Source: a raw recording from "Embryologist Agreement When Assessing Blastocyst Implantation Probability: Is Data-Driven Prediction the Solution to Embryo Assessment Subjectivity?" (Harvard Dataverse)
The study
The deposit holds 143 time-lapse recordings, each of one human IVF embryo. Its spreadsheets show that embryologists and a model graded the videos for implantation probability, and three embryologists gave Gardner scores (a standard embryo grading scheme). There are no treatment or control groups.

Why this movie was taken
It is one recording of the collection, assembled for grading and not chosen for any event, so it may be uneventful. This embryo's grade and outcome are not given. One living embryo lies in a round culture microwell of a time-lapse incubator (EmbryoScope-type, inferred). Grey is label-free transmitted light at one focal plane; there are no markers. The large ring is the well wall. There are 478 frames, about 15 min apart, from 1.4 h to 120.6 h on the instrument's clock (zero inferred to be insemination): frame 100 = 26.1 h, 200 = 51.1 h, 300 = 76.2 h, 400 = 101.1 h. Pixel size, insemination method and culture conditions are unknown; no stimulus is recorded. Frames were resampled to even steps, so a few repeat; later frames with no embryo in view were cut. Images are compressed, shrunk and unregistered, with corner labels blanked. Abrupt whole-field changes of position, focus or brightness are probably from the instrument or dish handling.

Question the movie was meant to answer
What visible changes does this embryo go through, and when, that an observer could use to judge its chance of implanting?

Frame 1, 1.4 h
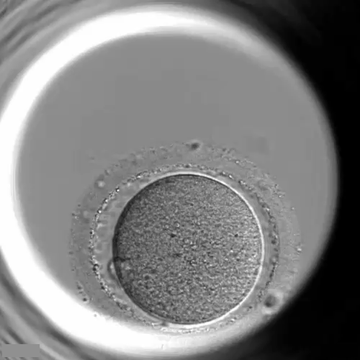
A human egg is beginning development, and at 1.4 h it is still one cell, with no pronuclei in view. The egg sits inside the zona pellucida, the glycoprotein coat that admits sperm and later holds the blastomeres together. I read the outer, evenly thick band as the zona and the uneven gap inside it as the perivitelline space, with refractile granules lining the zona's inner face. A small rounded body against the egg surface, beside a dark crease in the cortex, is probably a polar body, though a membrane bleb is possible. The cytoplasm is evenly granular with no large vacuoles. Cumulus cells are almost gone, with perhaps a remnant or two on the zona; stripping this early would fit sperm injection, but the method is not recorded.

In human zygotes generally, sperm-triggered calcium oscillations complete meiosis II, a second polar body leaves, and two pronuclei form and then disappear before the first cleavage. Maternal stores drive the early divisions until the embryonic genome takes over, around the four- to eight-cell stage; compaction and blastocyst formation follow by about day five. The recording tests how punctually and evenly this embryo passes those steps, which observers use to estimate implantation potential. Fertilization itself is not yet demonstrated here.

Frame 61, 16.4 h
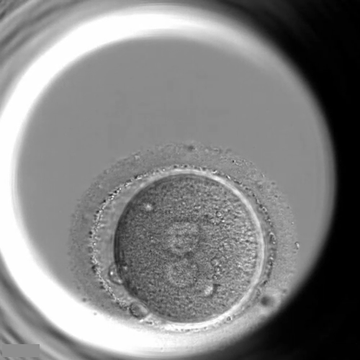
The egg has completed meiosis and become a two-pronucleate zygote, strong evidence of normal fertilization. From 2.4 h a second small body, initially lumpy, sits in the perivitelline space near the first. Its timing and persistence fit the second polar body, and the first body's persistence strengthens its reading as a polar body.

Two faint, granule-poor areas emerge by 8.9 h, one near the centre and one near the cortex beside the polar bodies. The latter is probably the maternal pronucleus, since the egg's chromosomes remain there after meiosis. Both enlarge and sharpen, and by 16.4 h they lie almost in contact. In human zygotes, sperm-centrosome microtubules and dynein draw pronuclei together while DNA replicates; neither process is visible here.

Coarser granules now lie mainly on the side away from the polar bodies, suggesting organelle redistribution. Bright inclusions, first seen at 11.4 h and two by 16.4 h, may be refractile bodies or small vacuoles.

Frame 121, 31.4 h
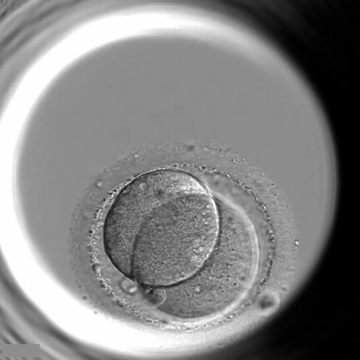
The zygote has completed its first mitosis and is now a two-cell embryo. Its pronuclei stay pressed together, and at 23.9 h small dark spots, probably nucleolar precursor bodies, line their contact. Both fade between 24.4 and 24.9 h, consistent with envelope breakdown at mitotic entry, when spindle microtubules in human zygotes gather both parental chromosome sets; no spindle is resolved here.

Two hours later, between 26.6 and 26.9 h, cytokinesis produces two blastomeres, presumably by actomyosin furrowing between frames. They overlap in projection yet look roughly similar in size, with little obvious fragmentation. The polar bodies lie at the cleft, suggesting a cleavage plane near the animal pole. Faint round clearings at 28.9 h may be re-formed nuclei. Both cells remain undivided at 31.4 h. This timing is close to the averages reported for embryos that become top-grade blastocysts, about 23.4 h for pronuclear fading and 26.8 h for two cells [PMC7365527].

One cortical inclusion enlarged and gained a sharp rim by 23.9 h, favouring a vacuole, then looked smaller, though focus could contribute.

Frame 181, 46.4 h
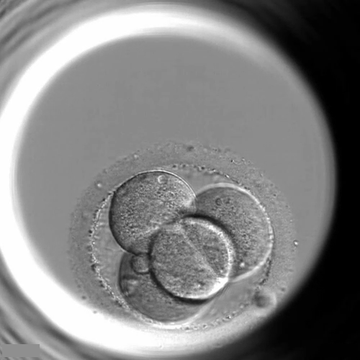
The embryo has completed its second round of cleavage and is now resting in the four-cell stage. Both blastomeres stay undivided through 37.9 h. One is furrowed at 38.1 h and split by 38.4 h, and its sister has divided by 38.6 h, so the two divisions are almost simultaneous. A two-cell stage of about 11.5 h argues against abnormally rapid direct cleavage, and four cells at 38.6 h is close to the 38.2 h average of embryos that become top-grade blastocysts [PMC7365527].

The daughters look broadly equal, with little fragmentation, and one overlies the others in a roughly tetrahedral packing. This usually means the two spindles lay crosswise, which maximizes cell contacts. The line crossing the front cell is probably the boundary between cells behind it, not a new furrow; it changes from branched to straight by 46.4 h, suggesting closer apposition, though focus may contribute.

Small rounded bodies at the cleft are probably displaced polar bodies, although a fragment is possible. No further division occurs by 46.4 h; in human embryos, DNA replication and rising embryonic transcription occupy this interphase, unseen here.

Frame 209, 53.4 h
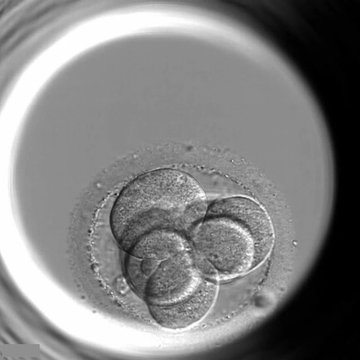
The embryo has left its four-cell interphase and entered the third round of cleavage, with its blastomeres dividing one after another. All four remain undivided through 51.4 h, so this stage lasted about 13 h, broadly typical for human embryos. By 51.6 h the lower blastomere is splitting, one daughter staying near the zona and the other tucked beneath the upper cell. The overlying front cell then lengthens at 52.4 h, pinches to a waist by 52.9 h and is two separate cells by 53.1 h, as expected of a contracting cleavage furrow. By 53.4 h the right blastomere has probably divided too, since it is smaller and a new profile lies beside it, giving about seven cells, although overlap makes the count uncertain. The upper blastomere still looks large and undivided.

These closely spaced divisions suggest similar cell-cycle timing, with one cell lagging slightly. Each cleavage partitions existing cytoplasm without growth, hence the smaller daughters. The refractile body now beside the zona is probably a polar body or fragment exposed as the lower cell divided; extensive fragmentation is not evident.

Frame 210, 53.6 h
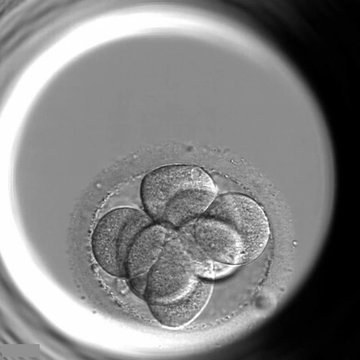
The last large blastomere has now divided, bringing the embryo to about eight cells and probably completing the third cleavage round. The undivided upper cell of 53.4 h is replaced by two smaller, roughly equal daughters, one still at the top and the other against the zona on the left, with a deep cleft between them. Cytokinesis therefore fell within one roughly 15-min interval, presumably driven by an actomyosin ring; the furrowing itself was not caught. A small round inclusion near the old cell's outer edge appears to have passed to the upper daughter, as expected when cleavage simply partitions existing cytoplasm.

The neighbours also shift and change outline, probably pushed as the daughters separated in the confined zona and adhesion was still loose. The whole round spans only about 1.5 to 2.5 h, so this cell's lag was short, a synchrony observers generally regard favourably. Overlap keeps the count of eight provisional, but no new fragmentation is evident.

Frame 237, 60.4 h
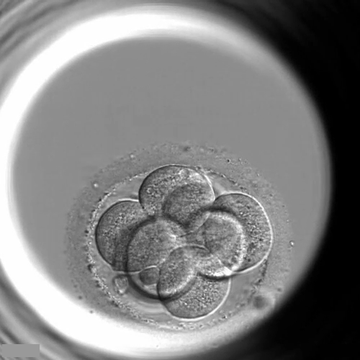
The embryo has paused at about the eight-cell stage, with no further cleavage between 53.6 and 60.4 h. Its blastomeres settle first: by 54.9 h the central cells are rounder and have shifted against one another, and by about 57 h the lower cell has drawn back from the zona. The arrangement then barely changes, which fits relaxation after mitosis followed by interphase. In human embryos this is when DNA replicates and the major wave of embryonic genome activation builds, neither of which is visible here.

The cells keep convex outlines and deep clefts, so compaction has not begun; E-cadherin adhesion and cortical tension normally drive it later. Several lens-shaped profiles are probably overlaps between stacked cells, so the count remains provisional. A small round body at the lower-left cleft, seen against the front cell, is probably a displaced polar body rather than a new fragment, because a similar body has sat in that cleft since the four-cell stage. No extensive fragmentation or cell loss appears, and a pause of roughly seven hours so far is no sign of arrest.

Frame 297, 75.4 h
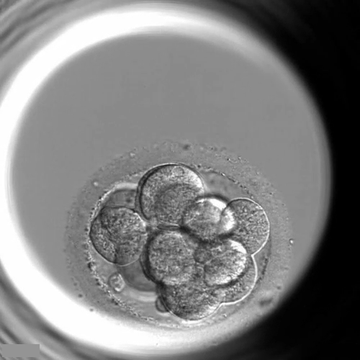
The embryo has ended its eight-cell interphase and entered the fourth cleavage round, with its blastomeres now dividing less synchronously than before. All cells stay undivided through 71.1 h, apart from small shifts in packing, so the stage lasted about 17.5 h, consistent with a normal pause rather than arrest. At 71.4 h the lower-right blastomere is the first to be replaced by two smaller cells, and the large lower-front cell has probably followed by 72.1 h. After a lull the right cell pinches at 73.9 h and is clearly smaller by 74.1 h. By 75.4 h the front-right and left cells have both split, one left daughter lying deeper, giving roughly 13 cells, although overlap keeps this count provisional. The upper cell, still carrying its vacuole-like inclusion, looks undivided.

Such staggering is common at this stage, as cell cycles drift apart; division this late generally depends on embryonic transcription, so activation has probably succeeded.

The small round body now protrudes beside the bottom cell, favouring a minor fragment or polar body over overlap. Outlines remain convex with deep clefts, so compaction is not evident.

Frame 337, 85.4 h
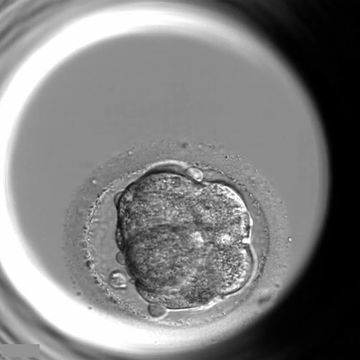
The embryo has compacted into a morula, its blastomeres pulling together until separate cells could hardly be told apart. The upper cell first appears to divide, by 75.9 h, so compaction follows directly on the fourth cleavage round. Central boundaries are fading by 77.1 h; by 78.6 h one right-hand cell still bulges out, and by 80.4 h it too is drawn in, so no whole blastomere is obviously excluded. By 82.1 h the mass is smooth and has drawn away from the zona. In human embryos, rising actomyosin tension at the outer surfaces, with E-cadherin holding contacts, drives this flattening; neither is visible here.

From 83.6 h the surface bulges again, and by 85.4 h a boundary crosses the mass and meets a notch on the right. This is probably partial relaxation of compaction or cells rounding for division; bright spots along the boundary may be small fluid spaces, but cavitation is not established. Small clear spheres bud from the surface at 83.9 and 84.6 h, some gone a frame later, so they are probably membrane blebs rather than fragments; the persistent refractile body is probably a polar body or fragment. Compaction near 80 h is timely, and masked boundaries now prevent a cell count.

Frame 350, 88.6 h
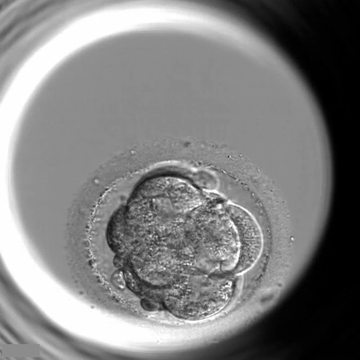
The embryo is partly decompacting: its blastomeres round up and bulge out again, reversing much of the smooth morula surface seen at 82.1 h. By 86.4 h the lower-right cell has a convex outline and a deep cleft behind it, while granular lobes emerge on the left and right. The right lobe grows into a broad dome by 87.6 h and persists to 88.6 h, favouring a whole cell partly behind its neighbour over a brief bleb.

Loosened adhesion or lower surface tension probably contributes. Mitotic rounding and fifth-round divisions may too, but no furrow is resolved, and bulging for over two hours is long for one mitosis. Cells still touch broadly, so this is not dissociation, and transient decompaction is known in human embryos.

The bright spots of 85.4 h fade by 86.9 h without growing into a cavity, weakening the fluid-space reading. Whether the bulging cells rejoin the mass or stay excluded matters for grading; small peripheral bodies remain outside.

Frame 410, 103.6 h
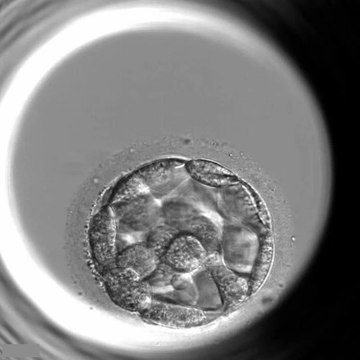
The embryo has become a blastocyst, its outer cells forming a rim around fluid. Loosening continues first, with distinct round cells at 91.1 h. A smooth, clear sphere nearly as large as a blastomere then swells from the upper-right surface at 91.9–92.4 h and is withdrawn by 92.6 h; another appears and goes around 92.9 h. Such brief, cytoplasm-poor swellings are probably large blebs, pushed out where the cortex is weak, rather than lost cells. Cells bulging at the lower left at 93.1 h are drawn back, and by 96.1 h the centre is smoother. Smaller profiles by 98.6 h imply further divisions, none clearly resolved. Small clear gaps appear between cells from about 97.4 h, enlarge by 101.1 h, and by 103.6 h form a broad, partly subdivided cavity, while the embryo swells to fill the perivitelline space.

In mammalian blastocysts, trophectoderm Na⁺/K⁺-ATPase drives salt and water inward, and tight junctions retain the fluid; neither is visible here. The rim cells are now stretched thin in places. The left cell still protruding at 98.6 h lies within the rim by 103.6 h, so it probably rejoined.

Rounded cells near the centre may be inner-cell-mass precursors, but some could be trophectoderm seen face-on. The zona shows no obvious thinning yet. Blastocyst formation around 101–104 h is timely; top-grade embryos averaged about 104 h in one series [PMC7365527].

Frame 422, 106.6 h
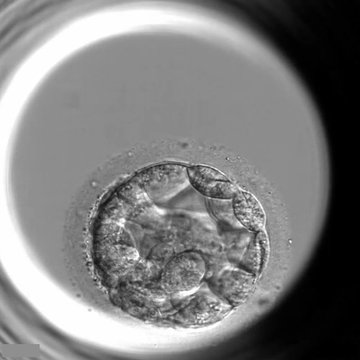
The young blastocyst keeps joining up its cavity, then partly collapses and begins to refill. Until 105.1 h it fills the zona, and the clear pockets near its lower rim close or become hidden while the upper space opens. Between 105.1 and 105.6 h it shrinks by roughly a tenth in diameter and a gap opens beneath the zona on the right. The stretched rim cells there become thicker and rounder, as expected when wall tension falls.

Fluid probably escaped through briefly opened trophectoderm junctions, perhaps helped by actomyosin contraction or a dividing rim cell; none of these is resolved. By 106.6 h the right gap has narrowed, though notches remain between the bulging cells, so the epithelium seems able to reseal and pump. Such brief, partial collapses are common in human blastocysts and need not mean damage.

Central cells now form a broader, smooth-edged mass behind one prominent round cell, strengthening the inner-cell-mass reading, though face-on trophectoderm remains possible.

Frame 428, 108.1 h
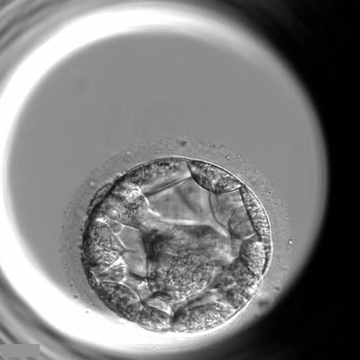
The blastocyst has resealed and pumped itself full again, recovering most or all of the diameter lost in the collapse. It widens by roughly 5–10% over 1.5 h, the gap under the zona on the right closes by about 107.6 h, and the bulging rim cells there flatten into a smoother, thinner wall. Sustained refilling implies working trophectoderm junctions and ion-driven water entry, so the collapse looks like a transient leak rather than damage.

Fluid pressure also pulls cells apart inside. Clear spaces widen between the left rim cells and the central cells, crossed by taut, straight strands that are probably cell contacts or cytoplasmic bridges under tension.

The prominent round cell broadens from 106.9 h, and by 107.9 h is replaced by a granular, angular patch, presumably as it spreads against its neighbours; focus may contribute. This stretched shape weakens my earlier inner-cell-mass reading, because face-on trophectoderm would look similar. The zona is not obviously thinner.

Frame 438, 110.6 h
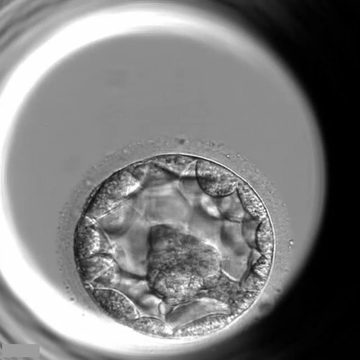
A cell in the central mass has almost certainly divided while the blastocyst goes on expanding. The angular patch loses its stretched corners by 108.6 h, and by 109.4 h one large, rounded cell stands out in front. By 110.1 h two smaller, roughly equal round cells occupy its place, and by 110.6 h they have flattened back into the mass. Rounding, splitting and re-spreading within about two hours fits mitosis, driven by cortical actomyosin tension and then cytokinesis, although neither spindle nor furrow is seen.

The mass is now more compact and clearly set off from the fluid, with a strand still tethering it to the left rim. That partly restores the inner-cell-mass reading I weakened at 108.1 h, though face-on trophectoderm remains possible.

After a slight dip at 108.6 h, perhaps a minor leak, the embryo grows to about 5% wider than at 108.1 h. Clear spaces widen around the mass, consistent with continued fluid pumping, and the zona band looks slightly narrower, possibly its first thinning. Several rim cells still bulge, so the trophectoderm is not yet evenly stretched.

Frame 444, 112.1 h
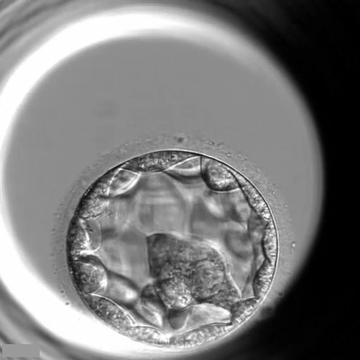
The blastocyst keeps pumping and stretching, widening about 6% more in 1.5 h, and that stretch pulls hard on one of the last links between its central mass and the left rim. A thin strand runs from the mass's upper-left corner to the rim at 110.9 h, and the corner is drawn into a sharp point from 111.1 to 111.6 h, as a cell contact under load would be. By 112.1 h the corner is blunter and farther from the rim, where a left rim cell has a smooth, rounded inner face. A faint line still leaves the corner, however, so the link has probably stretched, shifted or slipped from focus; a clean break is not shown.

The mass stays compact and anchored toward the lower-right rim, further favouring inner cell mass over face-on trophectoderm. Rounded cells resolve within it, and darker lobes appear beneath it at 112.1 h; rearrangement or division could explain both. Upper rim cells flatten into a band while others still bulge. The zona looks marginally thinner, as expected under rising pressure.

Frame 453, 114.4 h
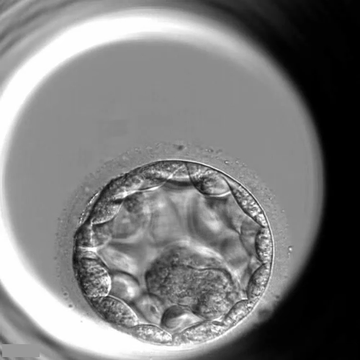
The blastocyst has lost fluid in a two-step partial collapse and begun to refill, while its central mass rounds into a compact dome. It stays full through 112.9 h, narrows by about 5% by 113.4 h, does not recover, then shrinks again to about 10% below its peak width at 113.9 h, when a wide gap opens under the zona at the upper left. By 114.4 h the gap has mostly closed and about a third of the lost width is regained. Rim cells there thicken and bulge inward as tension drops, but the cavity never empties. Fluid probably escaped through a trophectoderm leak that widened or reopened before resealing, with actomyosin contraction possibly contributing.

The mass keeps its pulled corner until 112.9 h, with a faint line still leading from it, so the tether was probably still loaded. The corner is gone by 113.4 h, as expected when outward pull eases. Two rounded lobes then stand out and blend together by 114.4 h, suggesting closer cell contact, though mitotic rounding is possible. This cohesion further favours inner cell mass.

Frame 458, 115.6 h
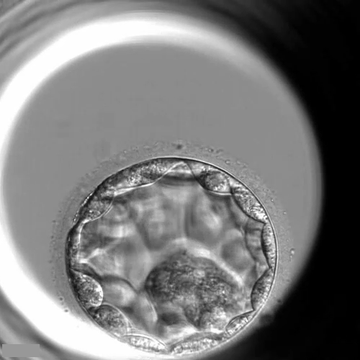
The blastocyst holds its seal and pumps steadily, widening by about 4–5% with no new collapse. If it swells equally in depth, that is roughly 14% more volume in just over an hour, so the trophectoderm's junctions and ion transport have evidently recovered from the earlier leaks.

The clearest change is on the left, where a granular cell bulges rounded into the cavity at 114.6–114.9 h. Its outline softens at 115.1 h, and by 115.6 h only a thin wall is sharp there, between two thicker neighbours. A hazy rounded profile remains behind that wall, so the cell has probably dropped out of focus as the embryo swelled, and flattening under tension is not established. The zona narrows most on this side, strengthening the case for thinning, but shows no breach.

The inner mass stays cohesive. A crease separating its lobes fades by 115.6 h, consistent with closer cell contact, though focus could contribute. A small ring-like body at its crest, seen at 115.1–115.4 h, may be a vesicle or cell debris. Several rim cells remain thick, so stretching is still uneven.

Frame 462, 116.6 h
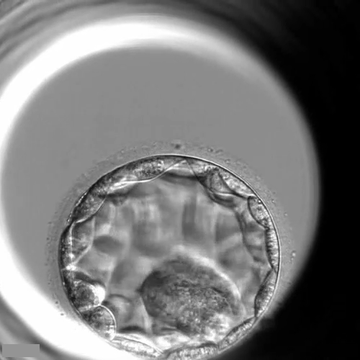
The blastocyst keeps pumping against an intact seal, widening by another 4–5% in an hour with no collapse, so the trophectoderm has now held pressure for about two hours. The stretch is taken up unevenly. The rounded, granular rim cell at the upper right spreads into a flatter, angular shape, while two lower-left cells still bulge into the cavity. The lower of these grows rounder from 116.1 h and has a sharp, convex inner face by 116.6 h. Because wall tension should flatten it, it may be rounding for mitosis, though no division is seen.

The inner mass becomes a smoother, single dome as its lobes blend, consistent with tightening cell contacts, although its crest also softens in focus. Its left edge is drawn to a small point by 116.6 h, suggesting that a contact still tethers it.

A curved boundary sharpens inside the left wall from about 116 h, outlining a broad, pale cell that spans the thin stretch of wall. The zona stays thin and unbroken, with no hatching.

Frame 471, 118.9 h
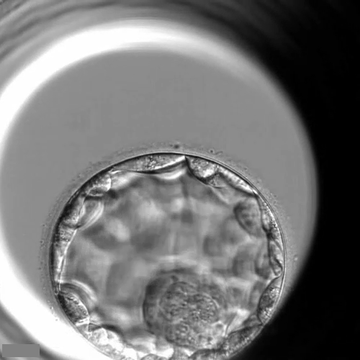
The blastocyst keeps pumping without collapse, but more slowly: it widens by about 6% in 2.3 h, roughly half its earlier rate. Stiffer resistance from the stretched wall and zona could explain this, as could slower pumping or small leaks. The zona stays thin and unbroken, with no hatching.

The inner mass changes most, narrowing by about a fifth and rounding into a smooth ball. Its left point is still drawn out at 116.9 h but gone by 117.4 h, so that contact has probably released, letting cell adhesion and cortical tension round the mass. Out-of-plane rotation could contribute. A rounded granular area within it at 118.9 h may be one cell or a small group; it does not establish lineage sorting.

The rounded lower-left rim cell flattens by 117.4 h with no clear division, weakening my mitosis reading. The left wall thins to a sheet by 118.9 h. New rounded profiles at the upper left and upper right could be dividing or bulging rim cells, but focus has shifted too.

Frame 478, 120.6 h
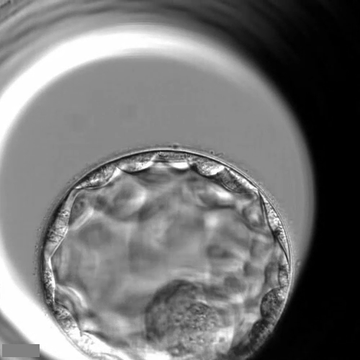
The blastocyst ends the recording still expanding, about 6% wider in 1.7 h with no collapse. That pace is slightly faster than before, so the slowdown at 118.9 h probably wasn't a mechanical limit.

The trophectoderm is becoming a more even sheet. The rounded upper-left cells flatten by 119.9 h without visible division, favouring bulging cells over mitosis. From 120.1 h the rim is a chain of lens-shaped cells, thick where cytoplasm lies and thin near their contacts, as expected under fluid pressure. A granular cell body now lies within the formerly thin left wall, and a boundary subdivides the long top cell's position; cell shifting, division or focus could explain both.

The inner mass stays a compact dome, its rounded granular area sharpening at 119.9 h without establishing lineage sorting. The zona is thin but unbroken.

Timely cleavage, blastulation and a cohesive inner mass are favourable; decompaction and repeated collapses are cautions. Implantation itself remains unknown.

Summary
A fertilized human egg divides its own cytoplasm into smaller cells, joins them by adhesion, then builds a pumping epithelium around an inner mass. Here two pronuclei appeared by 8.9 h, met by 16.4 h and faded at 24.4–24.9 h. Two cells were present by 26.9 h, four by 38.6 h and about eight by 53.6 h. After a pause of about 17.5 h, staggered divisions resumed at 71.4 h, consistent with successful embryonic genome activation, which is not visible here. The embryo compacted from about 77 to 82 h, partly loosened from 83.6 h with transient clear blebs, then opened small fluid spaces from about 97.4 h that became a broad cavity by 103.6 h. Trophectoderm normally pumps ions to draw in water behind tight junctions. The blastocyst shrank by about a tenth in width at 105.1–105.6 h and again, in two steps, at 112.9–113.9 h. It refilled each time, and by 120.6 h was nearly 40% wider than at 103.6 h. Its zona had thinned but not broken, and a compact dome, probably inner cell mass, lay against the wall.

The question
The movie answers this partly. It clearly shows gradable changes: two pronuclei (16.4 h), fairly even and synchronous cleavage with little fragmentation (26.9, 38.6, 53.6 h), compaction (82.1 h), cavity formation (103.6 h), and an expanded blastocyst with a cohesive inner mass and increasingly even trophectoderm (112.1, 120.6 h). The four-cell stage arose in about half an hour and the eight-cell stage in about two hours. Pronuclear fading, two-cell, four-cell and blastocyst times lie close to the averages of top-grade blastocysts, and eight cells came earlier than average [PMC7365527]. Decompaction (83.6–93 h) and partial collapses are possible cautions: repeated collapse after full blastocyst formation has been linked to aneuploidy [PMC11247853], although these were shallow, roughly a quarter of the volume if shrinkage was equal in depth. Cell counts after eight cells and inner-mass quality are limited by the single focal plane. Chromosome content, the uterus and the outcome are unseen, so one embryo cannot show which feature predicts implantation.

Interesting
1. The morula loosened for hours and put out clear blebs, one nearly blastomere-sized, that were withdrawn within an hour; its protruding cells apparently rejoined. Adhesion or cortical tension may have fallen temporarily, perhaps around divisions. Confidence is high for the loosening and blebs, moderate for rejoining and low for the cause. Live membrane, myosin and chromosome imaging, with cell tracking, would test this in donated research embryos.

2. After the first collapse the blastocyst regained nearly all its width in about 2.5 h and the rest, after a small dip, by about 4.5 h; after the second it took a little over 2 h. Junctions may leak at a pressure threshold or where a rim cell divides. Confidence is high for the size changes and low for the trigger. Three-dimensional volume tracking with a fluorescent dextran leak assay and mild Na⁺/K⁺-ATPase inhibition could separate leakage from slowed pumping.

3. The inner mass was drawn to points at its edge that disappeared by 113.4 h, as the cavity deflated, and again by 117.4 h, when it rounded up. Contacts or cytoplasmic strings to the trophectoderm may have held it under tension; such strings were associated with higher live birth rates in one series [PMC9366165]. Confidence is moderate, since focus and rotation could mimic release. Laser cutting of membrane-labelled strands would test for recoil, and NANOG, GATA6 and GATA3 staining would check lineage.

